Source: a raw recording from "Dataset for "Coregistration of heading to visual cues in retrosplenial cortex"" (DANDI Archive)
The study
The authors image calcium activity in posterior dysgranular retrosplenial cortex of awake, head-fixed mice inside a round, air-floated chamber with visual cues on its wall, and ask how this cortex relates the sense of heading to visual landmarks. Other recordings use other cue sets, other ways of changing heading, or imaging of incoming axons.

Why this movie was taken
It is one of many recordings, not chosen for what it shows. A motor turns wall and floor around male mouse SKKS088 with the second of two cue sets, which were swapped between recordings. Excitatory neurons express GCaMP6s (Slc17a7-Cre transgenic; brighter when calcium rises with firing). One two-photon fluorescence panel, in grey; 1.63 µm per pixel, about 780 µm across. The clip covers 0 to 59.6 s in 150 frames, 0.4 s apart (timed at 10 raw frames/s as in the paper; the file states about 20). Heading starts at 270 degrees and changes by about 21 degrees/s; full turns end at 17.4, 34.5 and 51.6 s. Cue positions are not recorded. Only the start of the first rotation block is included (600 of 7550 raw frames). Four raw frames are averaged per frame, the image is cropped, downsampled and lightly smoothed, and contrast is fixed. Sideways motion is corrected; focus shifts and bleaching are not.

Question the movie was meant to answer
Does the activity of individual retrosplenial neurons vary with heading relative to the chamber, and is any such pattern repeated from turn to turn?

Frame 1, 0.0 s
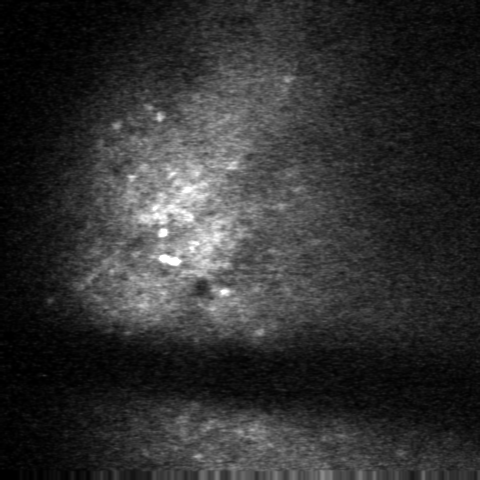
Excitatory neurons of the posterior dysgranular retrosplenial cortex receive visual input and, from thalamus and neighbouring cortex, head-direction signals. Other work suggests that this circuit ties the internal sense of heading to landmarks. When one of these cells fires, calcium enters through voltage-gated channels and GCaMP6s brightens, then fades over a second or more, so the reporter trails and smooths the spikes. Here the motor turns wall and floor around a fixed head, so cue views change without head rotation to drive the vestibular system. A cell tuned to heading relative to the chamber should brighten once per turn, about every 17 s, at the same heading.

At the start, at 270 degrees, a few compact, soma-sized bodies stand out strongly: one alone, a touching pair just beside it, and a dimmer one next to a small dark gap, probably a penetrating vessel. They may be firing, or may simply hold much indicator or resting calcium; one frame cannot tell. Most other neurons merge into a diffuse glow of neuropil and weakly lit somata, strongest around the bright cells, partly because illumination and expression are uneven. The wide dark band is probably the shadow of a large surface vessel, perhaps the midline sinus, with labelled tissue beyond it.

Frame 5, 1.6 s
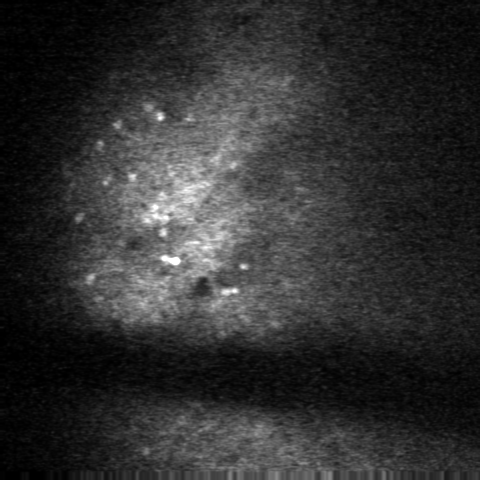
A few neurons probably fire or fall quiet independently as the chamber begins turning, and a small depth change may add to this at the patch's edge. A small cluster beside the lone bright cell peaks near 0.8 s and then dims, and the lone cell itself starts to fade, at a pace GCaMP6s decay could give. A neighbour lights up against the cell by the vessel from about 1.2 s. The touching pair stays bright, mainly the member nearer the vessel.

These cells change in different directions while the fine neuropil texture around them keeps its pattern, so a large shift of the imaging plane is unlikely. At the edge of the labelled patch, however, a thin oblique process fades over about a second while a rounded body appears near its end, which calcium alone explains less well. Slight movement of the brain as the mouse settles could do this. Somata are about 10 µm across and lose little light when displaced by a few microns (PMC7318612), whereas thin processes vanish easily. With only about 34 degrees turned, heading tuning is untested.

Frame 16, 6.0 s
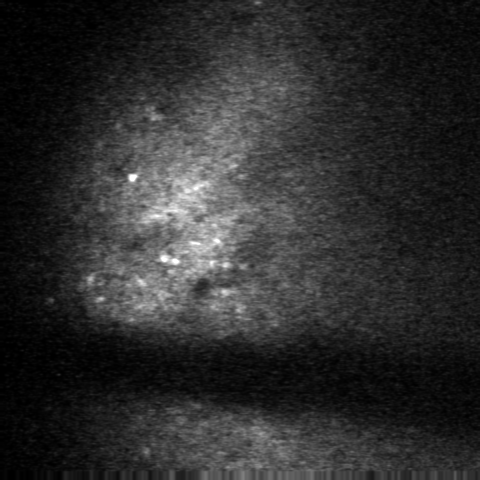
Individual neurons now rise and fall at different times around a vessel gap whose outline stays nearly constant, so at least some of these changes are probably calcium entering as cells fire rather than a shared focus shift. A soma between the touching pair and the middle of the patch brightens from 2.4 s, is strong by 2.8 s and remains active to 6.0 s with only slight dips, as repeated spiking would give. The cell by the vessel flares at about 4.0 to 4.8 s and is much dimmer by 6.0 s, while the neighbour that lit earlier has faded. Another cell, higher in the patch, brightens at 4.0 s, dips near 5.2 s and is brightest at 6.0 s. Within the touching pair, the dominant member dims until its partner matches it, so the two are not simply moving in and out of focus together.

The chamber has turned about 125 degrees, so staggered firing fits cells preferring different headings, but arousal, movement or spontaneous bursts could produce it too. Only a later turn can test repetition.

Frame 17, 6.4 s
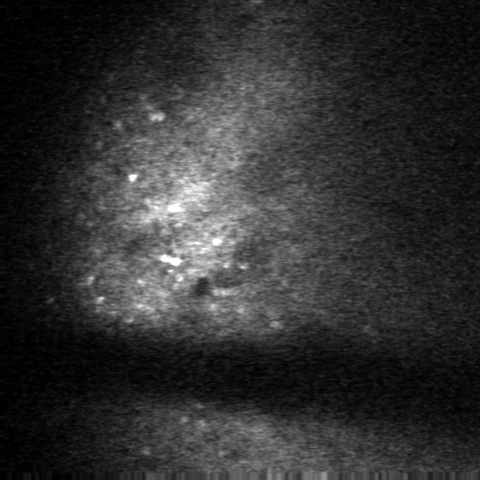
A soma in the middle of the patch probably begins a burst of spikes, since it rises clearly out of thin-streaked neuropil within this 0.4 s. That onset is fast but within reach of GCaMP6s when several spikes come close together. The dominant member of the touching pair and a soma nearby also brighten a little, while the cell higher in the patch stays as strong as before and the vessel gap stays equally dark.

A slight movement probably adds to the picture: the tissue shifts sideways by about 3 µm, small bodies emerge between the touching pair and the vessel, and some just above the vessel change shape. The neuropil texture nevertheless keeps its pattern, and very few cell bodies change beyond noise, so a large depth shift is unlikely. No behaviour is visible here to show whether the mouse moved.

The chamber turned only about 8 degrees, so a response to this particular heading cannot be separated from a spontaneous burst in one cell.

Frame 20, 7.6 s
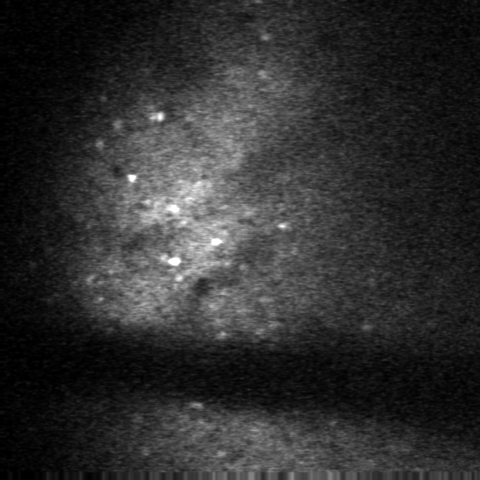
Several neurons change on their own in ways that fit calcium, with little sign of a depth shift across the patch. One member of the touching pair, the one farther from the vessel, fades steadily over the 1.2 s while its partner stays bright or strengthens. Focus would probably affect such close neighbours similarly, so the fade fits calcium clearance after a burst. A cell on the dimmer side of the patch, past the middle soma, climbs steadily from barely visible at 6.4 s to distinct at 7.6 s, a plausible GCaMP6s rise during repeated spiking. The middle soma peaks near 7.2 s and stays bright as its surroundings change, which supports the burst inferred at 6.4 s.

The small bodies around the vessel fade and the shadow beside it narrows. Those faint structures may reflect a minor movement, but the larger somata and the neuropil texture do not change together.

The chamber has turned about 160 degrees, so no heading has yet repeated.

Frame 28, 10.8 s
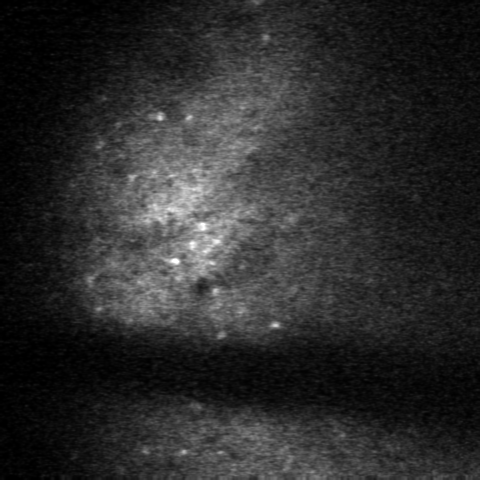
Activity in this cortex is probably passing from one set of neurons to another, as calcium clears from cells that were bright at 7.6 s and enters new ones. The cell higher in the patch fades progressively from 8.0 to 10.8 s, and the cell on the dimmer side of the patch is nearly gone by 9.6 s. Both suit GCaMP6s decay. The pair member farther from the vessel also fades, while its partner stays bright.

A tight cluster toward the vessel from the middle then lights up. Two neighbours about 34 µm apart appear together at 9.2 s and are strong by 9.6 s; a fainter body joins them to about 10.4 s, and the soma bright since 2.8 s fades among them by 10.8 s. These onsets come before the tissue slides sideways by about 10 µm at 10.0 s, so they favour firing over movement. The later dimming is less clear, although the vessel gap keeps its outline.

The cluster may share a preferred heading or simply a common input. It began after roughly 190 degrees of turning, so heading tuning predicts a return near 26 to 27 s.

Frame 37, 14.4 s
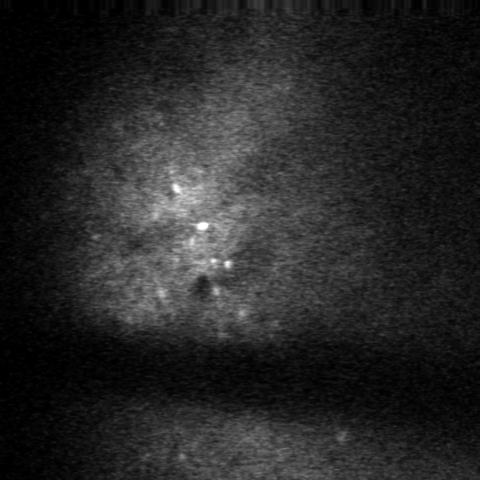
Two neighbouring neurons in the middle of the patch probably fire in overlapping but different patterns, and they are the same two that lit together at 9.2 s. The upper one has stayed active since then and is very bright by 12.8 s, which suggests sustained spiking. The lower one, about 34 µm away, dims by 11.6 s and flares again from 12.4 to 14.0 s, so it fires at least two bursts within this turn. A shared focus shift would hardly separate such close cells, and the vessel gap stays similar through the flare.

Meanwhile the touching-pair member nearer the vessel, bright since the start, falls to about a third of its signal between 10.8 and 13.2 s. This happens after 225 to 275 degrees of turning, while the middle pair brightens. A soma beside the vessel stands out from 12.8 s.

At 14.4 s the brain moves abruptly sideways by about 10 µm and many cells weaken in one step, including the lower middle cell. That last drop is too fast for GCaMP6s decay and is probably movement.

The lower cell's second burst peaks near 273 degrees; heading tuning predicts its return near 30 s.

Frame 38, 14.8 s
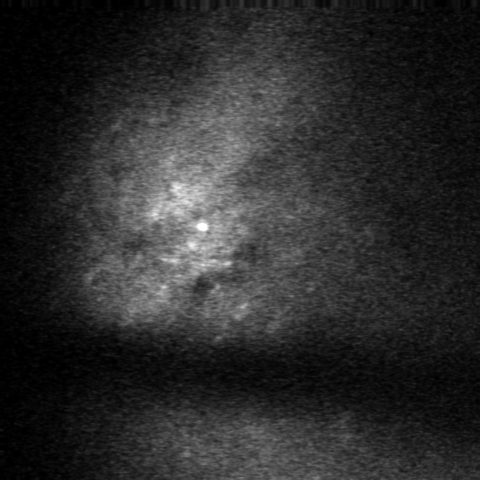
The imaging plane has probably shifted in depth again within 0.4 s, so most of the losses here are not neurons falling silent. The soma higher in the patch and the two compact cells just above the vessel lose their outlines together, leaving diffuse glow and thin streaks, and the cells beside the vessel weaken too. GCaMP6s normally takes longer than this to clear, and falling calcium would not reshape the vessel gap or deepen the shadow beyond the cells above it. Movement during the averaged frames may add to the streaking.

The strongly active middle neuron stays very bright through the shift, so its calcium probably remains high, from continued spiking or slow decay. Its lower neighbour looks slightly clearer, but that is too small and too entangled with focus to count as a second burst. The chamber has turned about 306 degrees, so no heading has yet repeated.

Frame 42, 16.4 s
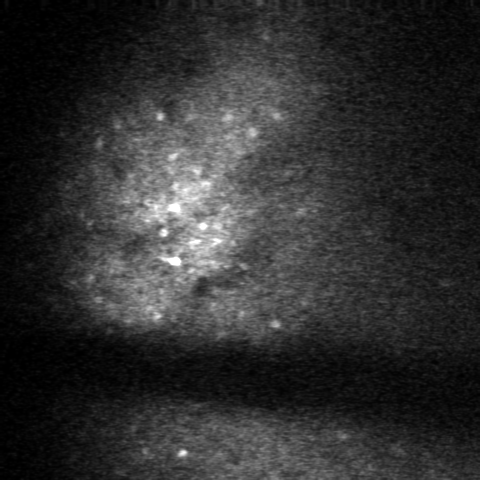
The imaging plane is probably settling back to a depth where cell bodies are sharp, which supports reading the losses at 14.8 s as movement. From 15.2 to 15.6 s, compact somata reappear across the patch and one beyond the dark band, while the vessel gap changes shape. Such a widespread return need not mean that these neurons began firing together.

Firing is more likely where single cells depart from that trend. The strongly active middle neuron fades while its surroundings sharpen, as expected if its spiking has slowed and calcium is clearing. The soma between the two dark gaps emerges at 15.6 s and is very bright with a short process by 16.4 s, perhaps a proximal dendrite. It is the member of the first touching pair that had dimmed from 11.2 s, well before the movement, so this is probably renewed firing after a pause of about four seconds, although returning focus sharpens its onset. The lone cell seen bright at the start also returns from 15.6 s.

After about 340 degrees, the first turn is nearly complete; heading tuning predicts the soma between the gaps to recover again near 33 s, and the lone cell near 33 to 35 s.

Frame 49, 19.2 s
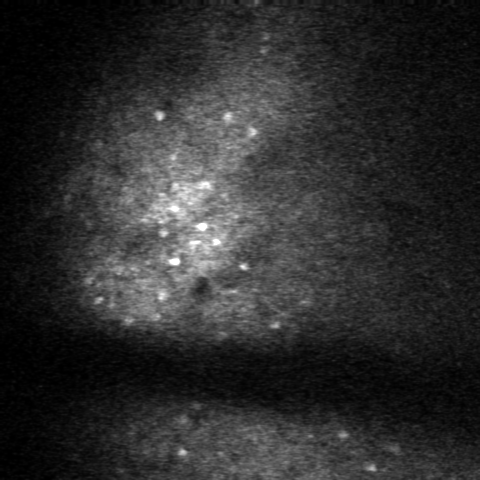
Several neurons probably stay active across the end of the first turn, and the lone cell that was bright at the start of that turn gives the clearest transient. It strengthens to about 18.0 s, holds until 18.8 s and drops by 19.2 s, after fading over the first five seconds of the movie. Firing near the same chamber heading on two passes makes it a candidate repeat. A vessel gap and neuropil texture that stay steady favour calcium over focus.

A soma in the middle of the patch brightens at 16.4 to 16.8 s and remains high to 19.2 s with only a slight dip, so it fires for longer than a single burst. The soma between the two gaps also stays bright throughout, over about 59 degrees of turning, so repeated spiking fits; its process fades, perhaps partly through focus. One neuron beyond the vessel gap emerges by 18.4 s and strengthens. Another nearby fades and returns repeatedly, so intermittent firing or focus remains possible.

The second turn is only about 37 degrees old. Heading tuning predicts the lone cell and the middle soma again near 34 to 35 s.

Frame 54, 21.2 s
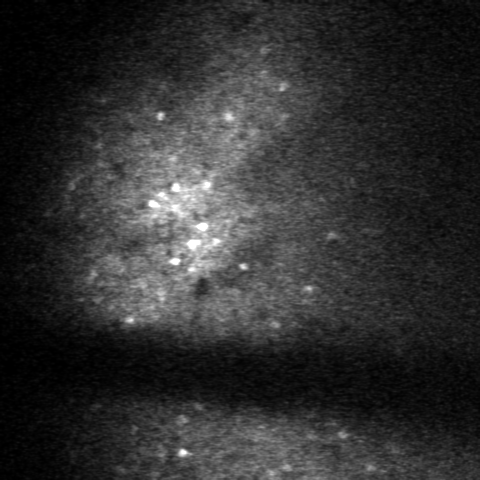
A new set of neurons is probably joining as earlier ones go quiet, and the headings last sampled in the first four seconds now recur. In the upper middle of the patch, the soma active since 16.8 s stays bright through 20.8 s and only begins to dim by 21.2 s. A small cell beside the vessel gap emerges at 19.6 s, is strongest from 20.0 to 20.8 s and then fades, a time course that fits a burst followed by GCaMP6s decay, as the gap and two neighbouring somata barely change. The lone cell falls away over the same time, as it did in the first turn.

By 21.2 s other somata brighten nearby while one beside them fades. However, new bodies also appear near the dark band and far from the patch, so part of this last step may be focus.

The chamber is about 80 degrees into its second turn. First-turn timing predicts the vessel-side flare near 21.1 to 21.5 s. The new flare is not that cell: it lies on the opposite side of the gap, about 60 µm away, and was dark at this heading in the first turn, while the first-turn cell remains dim.

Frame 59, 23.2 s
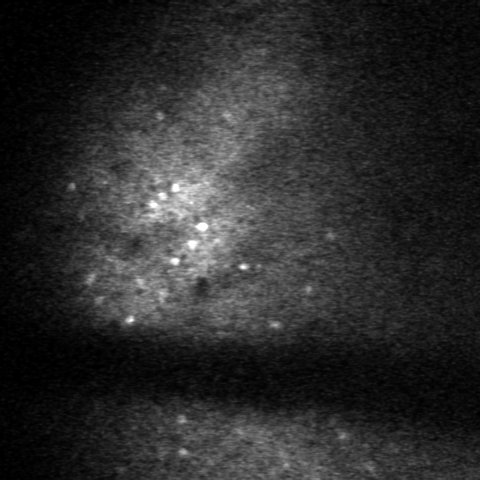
Calcium is probably clearing from several neurons while a smaller group stays active, but slight depth drift may blur some of the changes. In the upper middle of the patch, the soma active since 16.8 s falls to about half between 21.2 and 22.4 s. The small cell beside the vessel gap fades over similar times. This pace suits GCaMP6s decay, but streaks appear around 22.0 s and bodies higher in the patch and beyond the dark band also dim, so focus could contribute.

The two middle neurons that first lit at 9.2 s both stay bright to 23.2 s, so their activity spans far more headings than a narrow preference would allow. A soma near the dark band is strongest near 22.4 s, with a thin process seen leading from it at 22.0 s; its rise over about a second and slower fall suit firing, while the process may leave focus.

The chamber is about 122 degrees into its second turn. I see no vessel-side flare at 21.1 to 21.5 s, nor a high-patch cell peaking near 23.4 s as at 6.0 s. Both places stay dim, which weakens simple repetition for these two cells.

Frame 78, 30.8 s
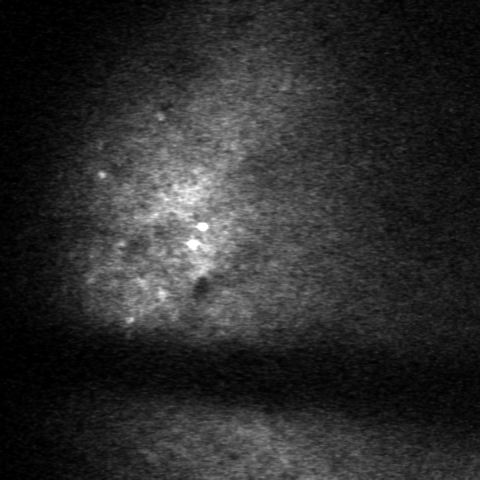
A soma between the two dark gaps probably falls quiet at nearly the same heading as one turn earlier, while the middle pair stays active. It dims from 28.4 s and is at about a third of its earlier signal by 30.8 s, after roughly 230 to 280 degrees of this turn; in the first turn it fell over 225 to 275 degrees. The bright middle pair and the steady vessel gap argue against a shared loss of focus, so reduced firing is the better reading.

The lower middle cell dims slightly by 27.2 s and is strong again from 29.2 s, which matches its predicted return near 30 s. It was nearly as bright from 20.8 to 25.6 s, however, so this is weak evidence of a preferred heading. Its neighbour stays bright throughout. Elsewhere, a soma higher up is bright from about 25 to 27 s and fades by 28.8 s, and the cell beyond the vessel gap peaks near 27.2 s, about 110 degrees later in the turn than its first-turn flare.

Of the cluster expected near 26 to 27 s, one faint member does rise from 25.6 to 28.8 s. Tuning predicts that the soma between the gaps recovers near 32 to 33 s.

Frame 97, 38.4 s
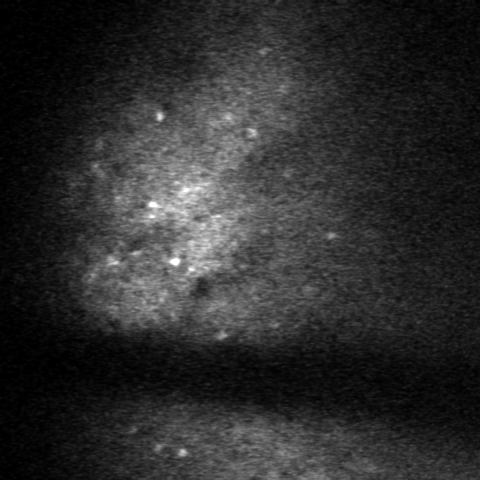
Firing probably passes from the middle pair to cells nearer the vessel as the second turn ends and the third begins. The lower pair member stays bright to about 36.0 s and is mostly gone by 37.2 s, so its long activity covered more than half a turn. Its upper neighbour holds to about 36.8 s and is weak by 38.4 s.

The soma between the two dark gaps recovers from 31.6 s, is bright by 32.8 s and holds through 38.4 s. It therefore paused at the same headings as in the first turn and resumed after about 310 degrees, close to the 315 to 320 degrees of its earlier return. This second match is better described as a preferred pause than as a preferred burst.

A small cell beside the vessel gap rises at 36.4 s, peaks near 37.2 s and dims by 38.4 s, at nearly the same heading as its 20.4 s peak and at the same place. It was silent at that heading in the first turn. The lone cell, bright near the start of both earlier turns, does not return now.

The steady gap favours calcium. The vessel cell should return near 54 s and the soma should pause near 46 to 49 s.

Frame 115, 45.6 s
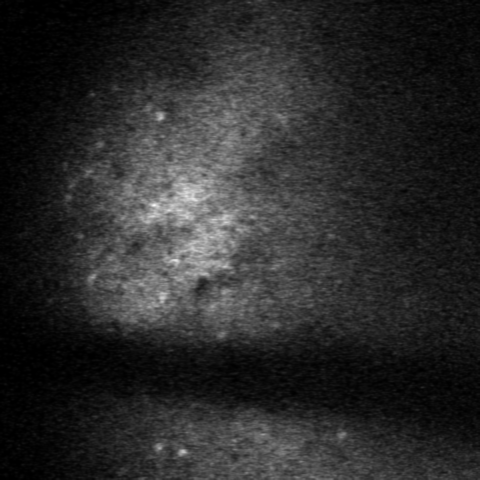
Calcium is probably clearing from several active neurons after short bursts, and the steady vessel gap favours firing as the main cause. The soma on the dark-band side of the second gap flares at 39.6 s, weakens by 40.8 s and has mostly gone by 42.0 s. A soma beyond that gap also peaks near 39.6 s but fades more gradually to 45.6 s. Two close bodies about 15 µm apart just above the vessel then light up at 42.0 s and clear over about three seconds. They are probably two neurons with shared input, because one of them also lit alone near 34 to 35 s.

The soma between the gaps dips briefly at 40.8 s, then stays strong to 44.0 s and falls to half by 45.6 s while cells beyond the dark band remain visible, which suggests its calcium has fallen. This fall starts after roughly 200 to 215 degrees of the turn, slightly earlier than in the first two turns. Its activity is broad, filling most of each turn, but a pause at similar headings has now begun three times.

The vessel pair peaks about 157 degrees into this turn; I recognise no equivalent earlier flare. Tuning predicts its return near 59 s.

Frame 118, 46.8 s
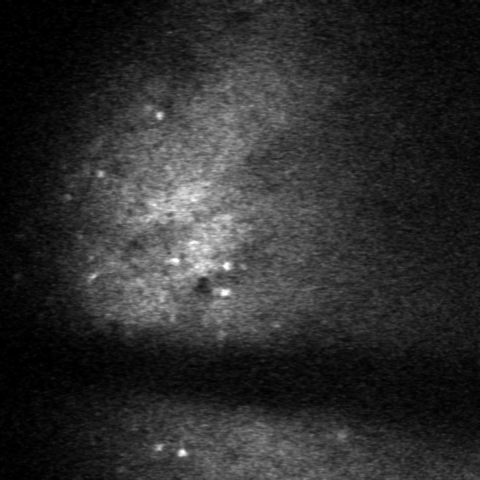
Two neurons just beyond the vessel gap probably begin to fire as the chamber passes about 240 to 260 degrees of its third turn. The lower one emerges at 46.0 s and strengthens through 46.8 s; the upper one, about 43 µm away, is not distinct until 46.4 s and then brightens. Their staggered, still-rising signals suit bursts loading GCaMP6s, perhaps from shared input.

The upper cell also flared at 12.8 to 14.0 s, after about 270 to 290 degrees of the first turn, but stayed dim at that heading in the second. It was bright at other headings too, as one of the pair seen at 42.0 s, so the match is weak. The lower cell flared near 4 and 27 s, at quite different headings, which argues against narrow tuning.

The soma between the gaps partly recovers to 46.8 s within its pause, while one nearer the dark band fades, so the cells do not change together. The lower cell of the middle pair is beginning to rise, as its predicted window of 47 to 48 s opens. The gap becomes rounder, so a slight focus change may contribute.

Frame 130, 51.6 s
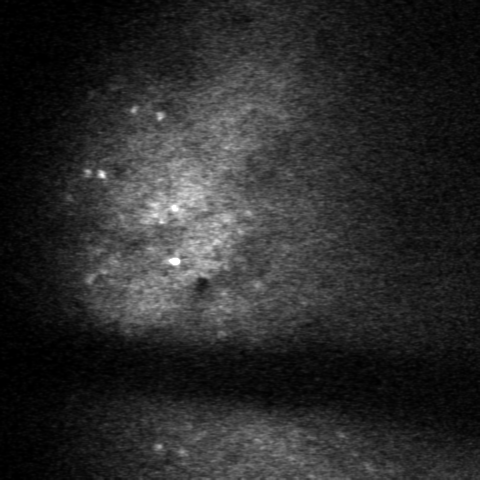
The soma between the two dark gaps probably resumes firing as the third turn ends, completing a pause that has now occurred once in each of three turns. It dims again after 46.8 s, is faintest at 48.4 to 49.2 s, recovers at 50.0 s and is very bright at 50.8 to 51.6 s, with a short process visible at 50.8 s. Recovery again comes after about 310 to 325 degrees, as it did near 15.6 and 32.0 s. A broad response with a gap at these headings fits better than a burst tied to the turn's end.

The lower middle cell returns in its predicted window: it is strong from 47.6 to 49.6 s and fades by 50.0 s, and its upper neighbour rises briefly near 48 s. They brighten while the soma between the gaps is dim, so a shared change of focus does not explain the pause. The lower cell was therefore active near 280 degrees in all three turns, although in the second turn it was active for most headings.

The two neurons beyond the vessel gap have faded by 49.2 s, as after brief bursts. Two further middle somata appear at 47.6 s and fade; another flares at 49.2 s and dims slowly.

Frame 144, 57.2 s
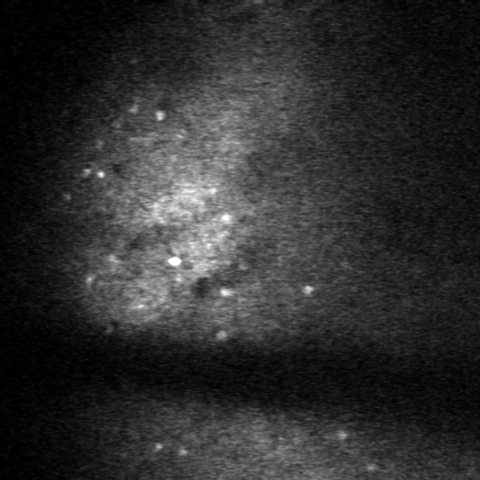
The soma between the two dark gaps probably keeps firing well past the end of the third turn, while other cells give short bursts. It dips slightly at 53.6 s, is bright again by 54.4 s, and is as bright at 57.2 s, about 118 degrees into the fourth turn, as it was at 51.6 s. It was also bright at these headings in each earlier turn, so this fits a broad response interrupted by one pause per turn. The next pause would fall after this clip.

Two middle somata about 27 µm apart act differently: one dims at 52.4 s, both are bright at 53.6 s, and both are gone by 55.2 s. Their peak coincides with the dip in the cell between the gaps, so a shared brightness change does not explain it.

A soma on the gap's other side flares at 52.4 s, and a faint body beyond the gap shows at 53.6 to 54.4 s. Neither is the small vessel cell predicted near 54 s, whose place stays dark, so its match between the second and third turns fails in the fourth. By 56.4 s two somata beyond the gap, about 135 µm apart, light up together, suggesting shared input. Somata beyond the dark band also sharpen by 57.2 s, so focus may contribute.

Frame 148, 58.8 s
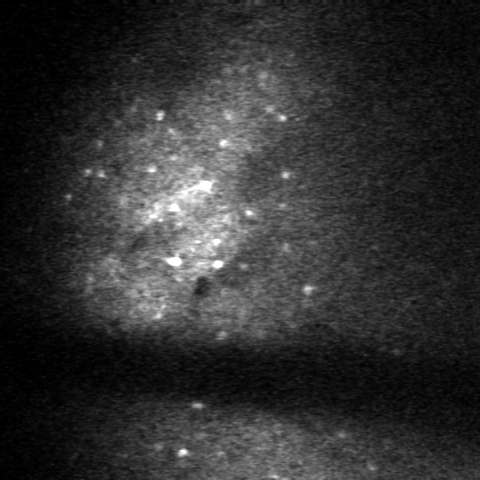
Several neurons probably begin firing in sequence as the chamber passes about 118 to 151 degrees of its fourth turn. One middle soma emerges at 57.6 s and is bright by 58.0 s; another, about 60 µm away, flares only at 58.4 s and is brighter by 58.8 s, with a streak leading from it, perhaps a dendrite. This stagger suits separate bursts loading GCaMP6s. The second soma lies where one fired from 16.8 to 21.6 s, but now begins about 50 degrees later in the turn than it fell quiet then, which weakens tuning for it.

A soma just above the vessel gap lights up at 58.0 s and stays bright. It lies where the brighter member of the vessel pair did, and so probably is that cell returning about 20 degrees early; its partner stays dark, so the two need not always fire together.

The soma between the gaps stays bright, further supporting sustained activity at these headings. The two somata beyond the gap now diverge: one fades away while the other dips and recovers, weakening the shared input suggested at 57.2 s.

Many small bodies also emerge higher in the patch, and cells beyond the dark band change in opposite directions, so focus may contribute.

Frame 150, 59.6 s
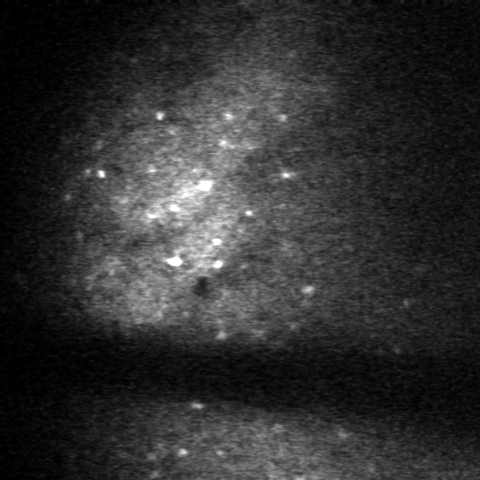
A few neurons probably stay active as others begin to quiet, with the chamber about 168 degrees into its fourth turn. The soma between the gaps and the upper middle soma remain very bright, so their calcium stays high. The streak from the upper one blurs into the glow within 0.4 s while the soma holds, which suits a process leaving focus better than calcium clearing. The other middle soma dims by 59.6 s, a possible start of GCaMP6s decay.

At the patch's far edge, one of two somata about 24 µm apart brightens sharply at 59.6 s while its neighbour does not, so a burst is plausible. A thin process near the dark band vanishes and small bodies higher up fade, so focus still contributes.

The soma above the vessel gap, at the place of the brighter vessel-pair member, stays bright. The body about 36 µm away that becomes clearer is not its partner; it lies where a soma was active from 2.8 to 10.4 s. The clip therefore shows cell-specific activity and one well-matched pattern, the pause of the soma between the gaps in three turns, but too few turns to show that heading is the cause.

